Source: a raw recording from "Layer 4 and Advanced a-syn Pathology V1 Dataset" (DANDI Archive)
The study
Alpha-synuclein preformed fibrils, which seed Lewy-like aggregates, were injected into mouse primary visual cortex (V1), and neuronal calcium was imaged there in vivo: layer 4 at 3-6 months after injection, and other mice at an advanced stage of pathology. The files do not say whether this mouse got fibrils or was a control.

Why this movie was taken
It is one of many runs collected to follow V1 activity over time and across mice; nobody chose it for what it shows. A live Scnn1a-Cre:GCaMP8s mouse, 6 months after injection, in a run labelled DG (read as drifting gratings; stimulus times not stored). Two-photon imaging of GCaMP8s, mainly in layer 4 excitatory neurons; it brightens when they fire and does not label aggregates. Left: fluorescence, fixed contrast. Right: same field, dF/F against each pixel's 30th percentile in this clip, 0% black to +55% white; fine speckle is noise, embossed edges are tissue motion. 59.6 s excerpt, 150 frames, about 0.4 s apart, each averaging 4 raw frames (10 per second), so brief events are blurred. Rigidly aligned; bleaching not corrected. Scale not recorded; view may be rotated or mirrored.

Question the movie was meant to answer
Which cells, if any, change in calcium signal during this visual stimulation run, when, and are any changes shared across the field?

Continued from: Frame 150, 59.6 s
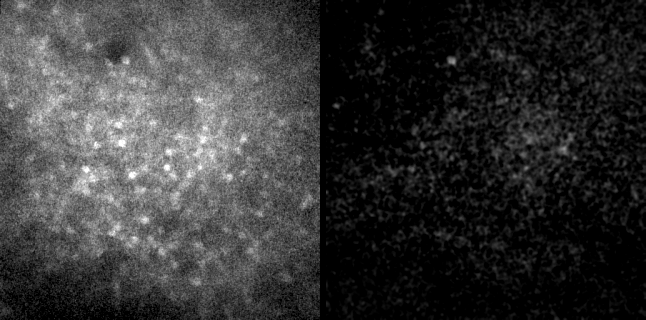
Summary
Layer 4 excitatory neurons receive thalamic and recurrent excitation, and inhibitory cells keep their firing sparse. Spikes admit calcium, which GCaMP8s reports as a fast rise and a slower fall. In this clip the neurons fired a few at a time in changing sets. Small groups appeared by 7.2 s. A left and a far-right neuron rose together near 10.0 s, but the left one stayed strong longer, and it fired again at 22 s. A low central cell returned repeatedly between 12.0 and 25.2 s. A close pair left of centre rose together at 25.6 s, its lower member having fired alone at 15.6 s, and the two diverged by 34.4 s. Two bottom-edge neurons were bright at 36.0 s and mostly faded by 37.6 s. Activity was sparsest around 40.0–42.8 s and 48.8–50.4 s. Late firing came mainly from a vessel-side neuron, from 51.2 s, and a far-left neuron, active from 45.6 s and strongest near 52.8 s. The field-wide haze repeatedly rose and collapsed by about 8–16% within 0.4 s. Its large swings left the cell bodies' pattern unchanged, so focus shift probably does not dominate it; shared activity in processes is likelier, with excitation light not excluded.

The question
The movie answers this partly. Individual neurons clearly change: the left cell is strong at 10.0–11.6 s, the bottom-edge pair at 35.6–36.0 s, the vessel-side neuron from 51.2 s and the far-left neuron at 52.4–53.2 and 56.4–57.2 s. Several rise from near baseline within 0.4 s or stay bright while the haze falls, which supports their own firing. A signal shared across the field also changes, as in the falls at 8.8, 34.4 and 48.8 s. It is mostly one field-wide component, and the number of active cells tends to rise 0.4 s after it (correlation roughly 0.3–0.5), so it probably carries some neural activity, as neuropil does in other V1 recordings (PMC5519560). The slow decline through the clip looks like bleaching or drift. Small groups overlap without a convincing population-wide burst of cell bodies. Without stimulus times, no response can be assigned to gratings, and one mouse of unknown treatment says nothing about pathology.

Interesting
1. Many of the brightest cell bodies in raw fluorescence barely change in dF/F. They could have high sensor expression, raised resting calcium or steady firing that the percentile baseline hides. I am confident of the pattern, not its cause. Lifetime imaging of a calcium sensor, or targeted recording, could separate these.

2. The close pair left of centre begins together at 25.6 s, but the lower cell fired alone at 15.6 s and by 34.4 s only the upper one stays bright. They may share input yet differ in tuning, inhibition or adaptation. I am fairly sure they differ and unsure why. Repeated gratings with known orientations, then paired recordings, would test this.

3. The haze rises and falls repeatedly, sometimes unevenly, with little change in the cell bodies' pattern; another run of this mouse and another mouse show swings of similar size. The clearest tissue movement, at 17.2–18.0 s, came while the haze was low. I am fairly sure focus is not the main cause; network activity is my leading guess and excitation light the rival. A calcium-insensitive marker imaged simultaneously, with laser power, running and pupil records, could separate them.

